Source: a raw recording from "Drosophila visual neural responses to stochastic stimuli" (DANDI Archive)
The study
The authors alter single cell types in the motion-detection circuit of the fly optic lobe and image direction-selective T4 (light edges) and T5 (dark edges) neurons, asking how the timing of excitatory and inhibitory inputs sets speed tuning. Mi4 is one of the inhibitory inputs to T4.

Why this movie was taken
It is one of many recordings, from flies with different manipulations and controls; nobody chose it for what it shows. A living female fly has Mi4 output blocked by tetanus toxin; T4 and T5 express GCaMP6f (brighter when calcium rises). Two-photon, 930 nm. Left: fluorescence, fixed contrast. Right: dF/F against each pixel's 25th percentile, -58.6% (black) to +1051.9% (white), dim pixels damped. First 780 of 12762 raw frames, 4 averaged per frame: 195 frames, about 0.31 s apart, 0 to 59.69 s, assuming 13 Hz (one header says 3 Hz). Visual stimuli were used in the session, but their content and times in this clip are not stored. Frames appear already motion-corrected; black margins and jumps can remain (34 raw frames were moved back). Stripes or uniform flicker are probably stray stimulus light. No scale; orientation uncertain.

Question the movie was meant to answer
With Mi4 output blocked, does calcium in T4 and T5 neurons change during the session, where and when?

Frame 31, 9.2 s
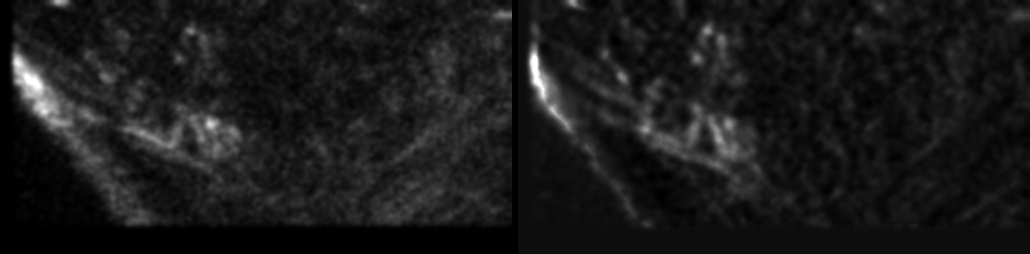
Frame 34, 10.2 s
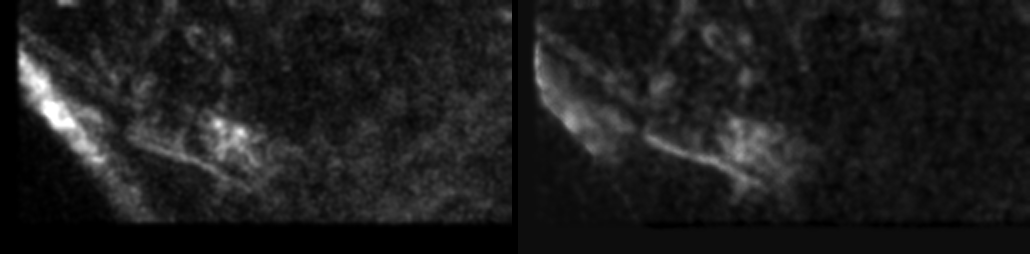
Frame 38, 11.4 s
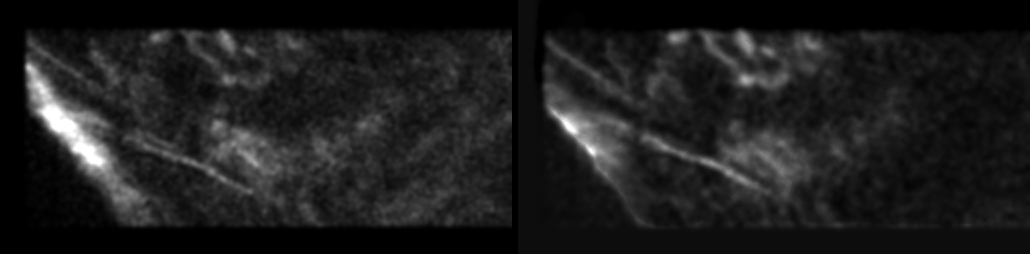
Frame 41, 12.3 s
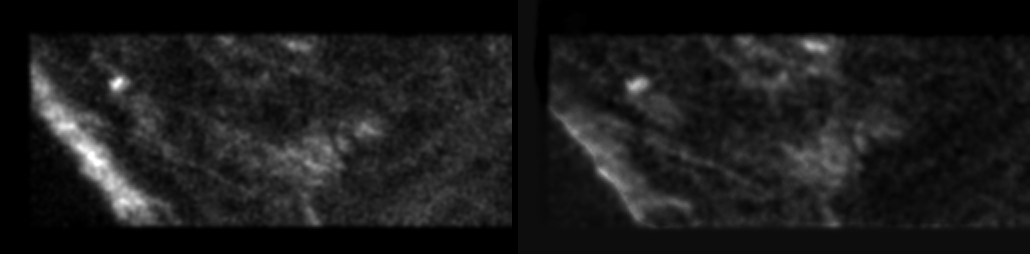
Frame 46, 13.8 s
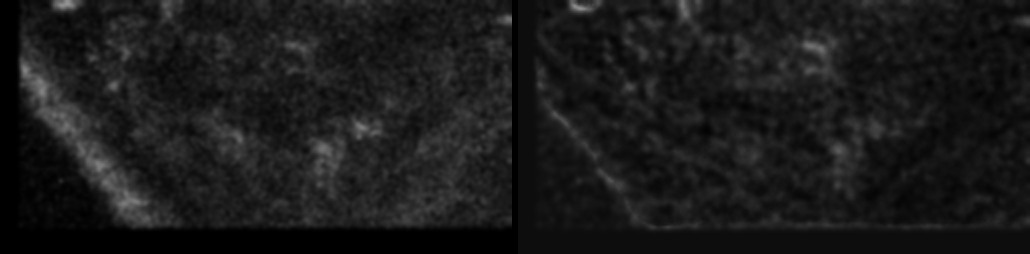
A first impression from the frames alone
Two sheets of processes are swept in parallel: the tuft zone moves deeper as the band wave moves toward its border end, and back again in darkening. Seen: from 9.2 to 13.8 s the active tuft moves step by step away from the thin neurite into deeper tissue while the band's peak moves toward the border end. In the second response, activity in deep processes runs back from the far side (25.5 to 26.8 s), through a bent process (about 27 s), to the angled neurite beside the band (27.7 to 28.6 s). The band itself is then only weakly active at its middle and silent at its neurite end. Inference: the band and the tuft zone are probably two retinotopic neuropil layers, for example dendrites in one and terminals in another, linked by the thin neurites. The return sweep is complete in one sheet and incomplete in the other, which could separate T4 from T5 layers without a separate label.

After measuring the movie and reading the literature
Moving edges sweep through two fly visual maps
In seven of seven screen-brightening events in three flies, activity in motion-sensing cells slid along two brain zones together, as expected if both hold a map of visual space; a matching return sweep in darkening was seen in one zone of one fly only.

Two limits come first. The stimulus log, a neuropil marker and a focus marker do not exist for this clip, so cause and layer are inferred. And the return sweep, half of the reader's claim, failed in the deep zone in 2 of 2 dark events.

T4 and T5 neurons report moving light and dark edges. In 3 of 3 brightening events in this fly, activity moves along the edge band from its neurite end to its border end (rho 0.96-0.98) while deep activity moves from the near tuft to deeper tissue (rho 0.83-0.95). Position in the two zones rises together (Pearson 0.68-0.94). The deep sweep is imperfect: the far tuft is briefly active first, and some later positions rise early. The path was also drawn after seeing the response.

In 2 of 2 darkening events the band is swept the other way over its border and middle parts (rho -0.98, -1.00), while its neurite third is silent. The deep zone shows no ordered return along the same path. In the first event three sites peak in the order reported, but the last is weak and rises early; the order is not kept in the second. The near tuft is almost silent too, so one complete and one incomplete sheet is not what the movie shows.

Light outside the tissue brightens and darkens slowly, matching the CacRNAi recording (r = 0.94), and the sweeps fall on these ramps. I infer a light edge followed by a dark edge. The paired light sweep also appears in 4 of 4 events in a second Mi4-TNT fly and a Mi1 control, where both zones change direction between cycles. Block of Mi4 is thus not needed for it. Pairing for dark edges was not shown in any fly, and three other movies could not be used.

The band cannot be named with confidence. In the main fly its border third responds to darkening more than to brightening, unlike a pure T4 dendrite layer; the second Mi4-TNT fly shows little of this. Light and dark sweeps also run in opposite directions, so contrast and direction are confounded, and T4 cannot be separated from T5 here.

The nearest opened paper, PMC8769539, already states that T4/T5 are retinotopically organized, and PMC5582866 gives the anatomy that predicts two linked maps. What remains is a clear view of known organization. The source paper could not be opened; its abstract does not discuss sweeps.

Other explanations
1. Drift, focus or registration. For: frames shift near 11-12 and 36 s; no focus marker exists. Against: shifts of a few px against a path of about 95, band motion in the opposite direction in darkening, repeats in two flies. About 0.03.

2. Intrinsic travelling wave. Against: timing on the stray-light ramps and flipped direction between cycles in two other flies. About 0.03.

3. Effect of the Mi4 block on the parallel sweep. Against: 2 of 2 brightening events in the one usable control show it. One control cannot exclude a change in strength or extent. About 0.04.

4. The near-end difference separates T4 from T5 layers (the reader's idea). Against: the border third of the band responds to darkening (2.41, 2.05) more than to brightening (1.71, 0.70), and the near deep zone is as silent in darkening as the near band. Contrast is confounded with direction. About 0.1; not tested directly.

5. In this fly the dark edge runs opposite to the light edge, and direction-selective subtypes or visual-field coverage explain the missing near end. For: band activity is early in brightening (about 0.5-4 s after the ramp starts) and late in darkening (about 3-7 s). Inferred from timing only; it does not explain the absent deep return. About 0.5, compatible with the main explanation.

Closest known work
Nearest: PMC8769539 (opened, passages). T4/T5 axon terminals in the lobula plate were imaged with ON and OFF edges in several directions; it states T4/T5 are retinotopically organized. Same: cell types, GCaMP6f, edges, retinotopy. Differs: terminals only, no Mi4 block, and the passages read do not show two zones swept together. What is left as new is only that display in one plane, which the anatomy predicts.

PMC5582866 (opened, passages): optic lobe neuropils are columnar and retinotopic; T4 dendrites in proximal medulla, T5 in lobula, both project to the lobula plate.

PMC13211874 (opened, passages): T4/T5 recordings start with ON and OFF edges in four directions for region selection, in another laboratory.

PMC7069908 (opened, passages): review; T4/T5 layers and retinotopic CT1 terminals, ON in medulla and OFF in lobula.

PMC5047565 (opened, passages): topographic maps of T4/T5 terminals with gratings.

PMC6797552 (abstract only): the anteroposterior axis inverts between medulla and lobula.

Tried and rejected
Reverse sweep along the deep path in darkening: 0 of 2 (rho +0.52, 0.01); the same measure finds the forward sweeps. A consistent lag: sign differs between events. Stray light from deep-tissue percentiles: contaminated (r 0.34), so a patch outside tissue was used. Pooled position correlation 0.71 over 61 frames mixes light and dark phases and was not relied on. The pooled -0.62 in the control reflects my choice of path direction. CacRNAi, third TNT and CT1 movies: unusable for sweeps. The first onset script stopped with an error and was rerun. 

Could processing produce it? Averaging 4 raw frames (0.31 s) blurs timing and hides short lags, but cannot create an ordered sweep over about 9 frames. The dF/F display was not used; I measured from the fluorescence panel. Rows left black by re-centring (frames 36-41, 117-120) remove the top of the field, not the measured paths. A single plane and a 60 s excerpt limit sweeps to 3 light and 2 dark, and may hide the deep part of the return. If the rate is 3 Hz rather than 13 Hz, times scale but order does not.

